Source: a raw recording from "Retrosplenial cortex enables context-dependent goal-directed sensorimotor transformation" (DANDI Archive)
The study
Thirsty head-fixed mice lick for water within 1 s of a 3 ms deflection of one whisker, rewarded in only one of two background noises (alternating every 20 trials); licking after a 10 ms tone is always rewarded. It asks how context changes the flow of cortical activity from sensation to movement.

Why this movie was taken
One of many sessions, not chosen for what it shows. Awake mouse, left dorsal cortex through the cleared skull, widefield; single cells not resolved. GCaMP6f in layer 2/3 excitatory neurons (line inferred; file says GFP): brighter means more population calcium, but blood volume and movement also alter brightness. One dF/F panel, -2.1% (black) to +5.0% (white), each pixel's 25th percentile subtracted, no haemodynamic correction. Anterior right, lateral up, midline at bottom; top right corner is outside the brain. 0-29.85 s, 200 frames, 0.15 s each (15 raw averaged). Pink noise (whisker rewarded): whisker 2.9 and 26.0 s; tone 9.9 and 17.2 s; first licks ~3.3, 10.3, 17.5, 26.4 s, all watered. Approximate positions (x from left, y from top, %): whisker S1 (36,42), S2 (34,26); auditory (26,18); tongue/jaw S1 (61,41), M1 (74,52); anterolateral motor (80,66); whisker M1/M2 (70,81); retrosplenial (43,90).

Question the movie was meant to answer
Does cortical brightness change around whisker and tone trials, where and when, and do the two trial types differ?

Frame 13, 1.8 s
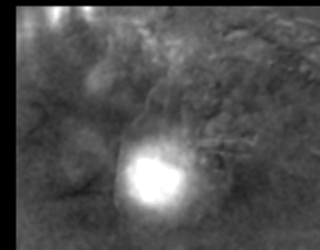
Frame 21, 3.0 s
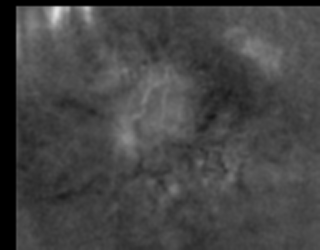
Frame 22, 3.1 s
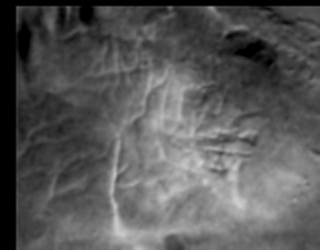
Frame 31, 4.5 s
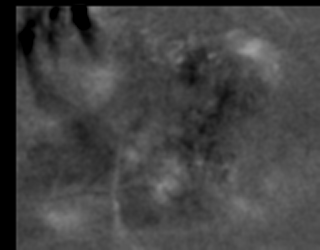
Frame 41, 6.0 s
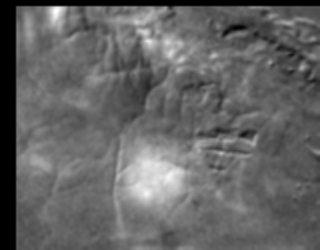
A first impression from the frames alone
At least two distinct brain-motion states separate licking from limb-burst movement. Seen: around licks (3.1, 10.2, 17.4-19.5, 26.3-28.1 s) the anterolateral patch turns dark, the posterolateral margin darkens and the long posterior vessel turns bright. Around limb bursts (1.7, 6.0, 12.8 s) frontal and tongue/jaw vessel edges sharpen, but the margin tabs and the patch stay bright. Mixed states occur: at 4.2-5.1 s the margin stays black after most edges have faded and the patch is bright again. The notes call the patch ambiguous because it does not follow the edges; two motion modes would explain that. Inference: jaw opening or bracing and trunk or limb movement displace or tilt the brain differently, so these image features could serve as a behaviour readout in a movie without body video, and a single motion regressor would be inadequate.

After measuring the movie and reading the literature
Licking distorts this mouse's brain image distinctively
In two recordings of one mouse, all 8 listed licks distorted the brain image in one repeatable way and a second state, usually just after licking, distorted it in a partly opposite way, so part of what looks like brain activity in these films is not calcium, although which body movement causes the second state is untested.

The key test, matching each image state to a filmed body movement, cannot be run: these clips carry no video and only first licks. Jaw versus limb is therefore untested.

What is seen is a repeatable lick state in one mouse. At 4 of 4 listed licks here, and 4 of 4 in a second session, the anterolateral patch turns dark, 0.1-0.35 s before the listed lick. Surface vessels and midline brighten; the posterolateral tabs usually darken, less reliably. In 5 burst clusters the patch stays mostly bright (dark in 1 of 30 frames; 5 of 19 in the second session).

Edges in bursts are not just sharper; they are largely reversed. Around tongue/jaw cortex the corrected lick-burst correlation is -0.81, close to one axis pushed both ways; across the interior it is -0.51, and in the second session only -0.29. A second axis adds a modest 0.077 of explained variance in the second session, against at most 0.039 for 200 rest-derived axes. All 17 events classify correctly when left out, though bursts were picked from the images. Vessel brightening is mainly symmetric in 8 of 8 licks and mixed in bursts. So a single unsigned regressor would miss the reversal, and a signed one would leave a small but real part.

Much limits the wider claim. Eight of 10 burst clusters begin within 0.45 s of a lick-like run, so rebound or a post-lick movement is a serious rival; limb cortex is bright in licks too. Of five movies opened, only the same mouse's repeats in full. One GFP mouse shows the opposition for 2 of 3 licks; the other shows a lick-like picture in a trial scored no-lick; a third mouse's licks agree in 2 of 3; one had no licks. It is not a general behaviour readout.

Similar vessel and margin changes in GFP mice show calcium is not required. Whether tilt, compression, vein emptying, blur or muscle at the window edge makes them is open; a net-brightness test was inconclusive. Processing could contribute: averaging 0.15 s spans about one lick cycle and smears fast motion, and 25th-percentile subtraction sets the resting level, but local-rest differences keep the reversal and no frames repeat. The excerpt holds four licks.

The source paper does not report these states in what I could read; it mostly analyses the time before jaw opening. The nearest paper, PMC12119086, already says licking/chewing and locomotion move the brain. What is left is the reversed, partly two-component pattern in one mouse: a useful caution, not a finding about cortical activity.

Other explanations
A. One jaw-driven motion swung both ways, burst = rebound or post-lick movement (about 30%). For: 8/10 clusters start within 0.45 s of a lick-like run ending; jaw-region anticorrelation -0.81 corrected. Against: 1.65 and 5.25 s; second-axis gain above null; patch/tab dissociation. A rebound trigger is also compatible with two image components.
B. Blood-volume change as the whole cause (about 5%). For: slow dark vessel trees exist (PB200 22.8 s, RD045 about 5 s). Against: onset within 0.15-0.3 s.
C. Calcium as the cause of edges and margin (under 3%). Against: present in GFP mice.
D. Display, splice or averaging as the whole cause (under 3%). Each frame averages 0.15 s, about one lick cycle, so back-and-forth motion is smeared and could make profiles symmetric; it cannot make the sign reversal or the patch change.
E. Muscle or tissue at the window margin, not brain motion, for patch and tabs (about 40% for those features, can coexist with the best explanation).

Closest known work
Nearest: PMC12119086 (opened, passages): GFP imaging study saying brain moves relative to skull, most strongly at locomotion onset and with chewing/licking (masseter). Same: licking moves the brain; GFP signals change without calcium. Differs: its motion figure, by caption, quantifies locomotion onset; passages read do not compare lick and body-movement patterns.
PMC7318612 (opened, passages): lists breathing, locomotion and licking as causes; corrects z-motion using labelled vessels. Differs: demonstrated for locomotion; two-photon.
PMC9088923, PMC12214772 (abstract openings only): motion-correction methods.
A remembered study of abdominal drive of brain motion was not found; a lead only.
Left as new: within one mouse, a sign-reversed, partly two-component edge pattern in lick versus other states through intact skull.

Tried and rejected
Unsigned edge energy: rises in both states. Tabs as lick readout: fail at 3.6-5.1, 11.3, 19.1 s and at the second session's 16.8 s lick. Posterolateral corner in other mice: dips in PB191 and PB200, not RD045, and dips in RD043 without listed licks. Map skewness as vessel score: inconsistent. Net vessel brightness to separate blur from emptying: inconclusive. Displacement in micrometres: not obtainable without raw fluorescence. My earlier wording that burst vessel profiles are 'mostly a sideways shift' was too strong: 6/9.

